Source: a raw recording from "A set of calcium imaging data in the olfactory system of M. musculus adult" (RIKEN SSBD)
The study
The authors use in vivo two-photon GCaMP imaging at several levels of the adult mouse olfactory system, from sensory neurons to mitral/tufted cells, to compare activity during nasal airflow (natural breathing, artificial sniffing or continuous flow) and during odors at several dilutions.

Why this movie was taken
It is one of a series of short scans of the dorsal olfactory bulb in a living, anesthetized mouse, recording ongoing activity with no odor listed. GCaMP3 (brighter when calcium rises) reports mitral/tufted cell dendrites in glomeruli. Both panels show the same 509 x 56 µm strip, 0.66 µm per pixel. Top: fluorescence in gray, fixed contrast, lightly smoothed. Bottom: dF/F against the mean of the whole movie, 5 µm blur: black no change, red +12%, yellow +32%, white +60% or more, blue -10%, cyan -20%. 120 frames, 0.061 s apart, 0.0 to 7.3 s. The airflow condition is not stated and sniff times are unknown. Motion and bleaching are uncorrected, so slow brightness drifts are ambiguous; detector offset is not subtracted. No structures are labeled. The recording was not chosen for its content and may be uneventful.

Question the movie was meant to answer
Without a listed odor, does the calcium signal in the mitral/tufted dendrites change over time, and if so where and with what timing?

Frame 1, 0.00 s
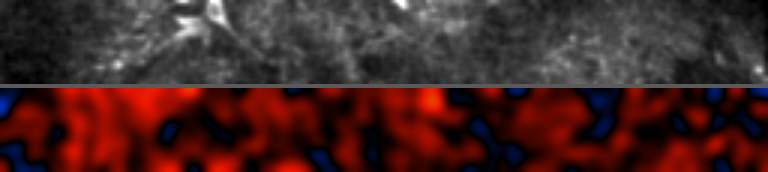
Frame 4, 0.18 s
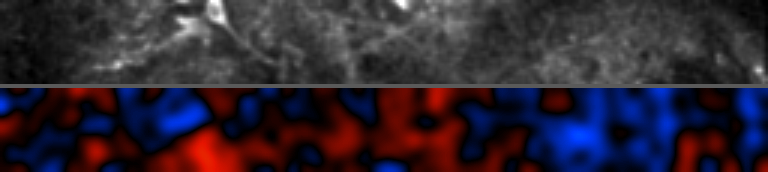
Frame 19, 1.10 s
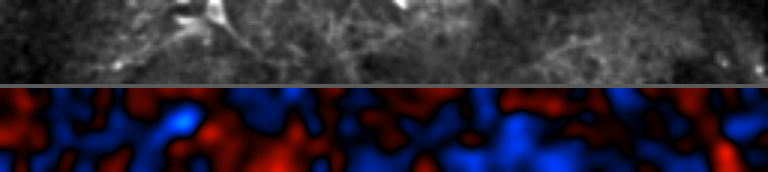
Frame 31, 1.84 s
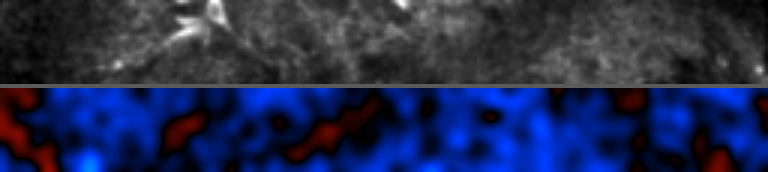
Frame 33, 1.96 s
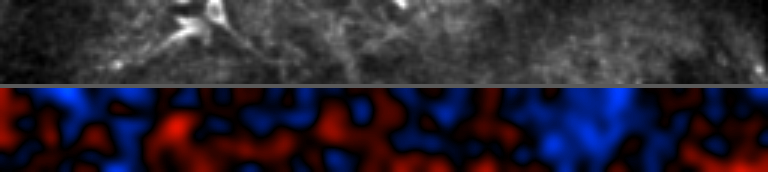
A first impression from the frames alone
Neighbouring territories share a rhythm near 2.9 Hz, but the middle leads the distant by about a quarter cycle. Frames: middle and distant neuropil rise and fall by a few percent at about 0.35 s spacing. The middle often brightens or fades first, by about 80-90 ms (clear near 1.96-2.09, 3.68-3.80, 6.07-6.19 and 6.81-6.99 s). Known: anesthetized rodents breathe at 2-4 Hz and airflow can drive sensory neurons without odor. Inference: two glomeruli respond to the same airflow at different phases. A delay is harder to explain by one strip-wide brightness change, but tissue tilting through focus with each breath could imitate it.

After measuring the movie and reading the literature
Neighbouring smell-map patches pulse out of step
With no odor listed, one patch of a mouse's olfactory bulb pulses about 2.9 times a second, roughly a fifth of a cycle behind the tissue beside it, which fits the already known breathing-linked activity of this brain region.

No breathing trace, airflow block, calcium-insensitive channel or depth measurement exists for this recording, so breathing as the cause and calcium as the signal are inferred. What can be tested is whether two zones of mitral/tufted dendrites really pulse out of step.

They do, in this strip. Both zones peak at 2.85 Hz with 2-3% rms modulation. The middle runs about 77 degrees, 74 ms, ahead of the distant patch. Without any band filter it is ahead in 20 of 21 cycles, mean 78 degrees, and both halves of the recording agree.

Some statistics are weaker. Phase-randomized coherence gives p = 0.035-0.065. A strict null, one shared rhythm plus each zone's leftovers with randomized phases, yields an offset this large in 11% of runs, and a phase-wander test I had relied on also passed in 3 of 11 pairs at a control frequency, so I dropped it. The consistent sign and the spatial pattern carry the case.

The reader asked for step or gradient. Phase stays near 70-90 degrees up to the distant patch, falls to zero over 13-26 um, stays flat, and returns beyond its far side. A tilting plane would not naturally do that. In-plane movement follows the rhythm but explains about a hundredth of the brightness change. Line timing runs down the strip and cannot separate zones side by side, though it blurs the size of the delay.

One amendment matters. The dim zone and, weakly, the left and right share the middle's phase, so the safest description is one patch lagging its surroundings. Left-plus-right removal halves the middle's rhythm and leaves a remainder still ahead; strong power is limited to x 320-680. The middle is slightly more likely than not a signal of its own. A periodic signal cannot say which zone truly comes first.

Two of two other fast strips show a 2.7-2.9 Hz rhythm with more than one phase, in 16 and 6 of 19 blocks, with none of 38 at 5 Hz. Offsets vary and some neighbours are nearly in phase. In one strip a pulsing patch lies beside nearly still tissue, which favors calcium over mechanics.

The result is ordinary. Odor-free breathing-locked activity with varied phases is reported in anesthetized mice (PMC7378796; PMC6597857), and anesthetized breathing of 160-200 per minute brackets this rhythm. The source is very probably Iwata and colleagues 2017, which I could not open; the record says such strips were scanned to follow single sniff cycles.

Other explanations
1. A shared breathing-linked background (out-of-focus neuropil, axial movement or blood) in the middle and its surroundings, with one local source, the distant patch: about 30%. For: common phase; removing left+right cuts the middle from 2.2% to 1.0%. Against: left and right blocks do not reach the 15x criterion while middle blocks do; the middle's remainder is still about 90 deg ahead, though at coherence 0.47 only.
2. Axial movement or tilt explains both zones and the lag: about 10%. For: x movement follows the rhythm (coherence 0.87-0.94) and template contrast oscillates. Against: phase steps and returns instead of grading; file 51's isolated patch. Depth motion was never measured.
3. One in-phase rhythm with the offset made by leftover fluctuation: about 5%. For: 11% in the strict null. Against: 20 of 21 cycles have the same sign, and both halves agree.
4. Line-scan timing: under 3%. Both zones share the same rows and the lag is present in every row band (57-101 deg).
5. Two unrelated steady rhythms: about 3%. Rates match to 0.2%.
6. Aliased heartbeat: about 2%, for the frequency reason above.

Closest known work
PMC7378796 (opened, passages) is the nearest: two-photon GCaMP6f at baseline in anesthetized and awake mice. Same: without odor, glomerular sensory terminals and tufted/mitral cells lock to breathing with a distribution of preferred phases (Figures 1I-J and 2F-I by caption). Differs: breathing recorded, cell bodies and sensory terminals, GCaMP6f; passages read do not map phase across adjacent glomerular dendrites. Left as new: only the sharpness of the phase border.
PMC6597857 (opened, passages): clean-air inhalation excites 9.5% of superficial tufted cells, no mitral cells, 1 of 72 sensory glomeruli, with some suppression. Differs: 0.25 Hz artificial inhalation; rarer.
PMC3578271 (opened, passages): juxtaglomerular background spikes lock to a breathing phase, but no spontaneous neuropil calcium change except with deep breaths, which speaks against easy detection; breathing kept at 160-200 per minute (2.7-3.3 Hz), matching this rate.
PMC5179112 (abstract only): odor-free respiratory bursting stated as established.
Iwata et al. 2017 (not accessible, not opened): probable source.

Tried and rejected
In-plane motion (0.02-0.05% predicted). Line-scan delay (lag in every row band). Smooth tilt (phase steps and returns). Repeated frames (none). Band filtering as the maker of the offset: the unfiltered per-cycle measure gives the same 78 deg. Averaging: row means combine lines up to one frame apart and blur the size of the delay, but both zones use the same rows. Gray-panel smoothing could soften the border, not create a lag. Frame excerpting: all 120 frames were used. dF/F against the whole-movie mean can add slow drift, not a 2.9 Hz phase step; the dF/F panel was not used. Withdrawn: the phase-wander test (3 of 11 false positives at 5 Hz) and the white-noise simulation as a strong null. Downgraded: the middle as a second glomerulus. Axial motion was examined only through template contrast, which calcium also changes. File 32 region a crosses a phase border, so its row slope of 219 deg is not scan timing. Positive control: file 51's patch, 4.7% rms beside 0.5%.

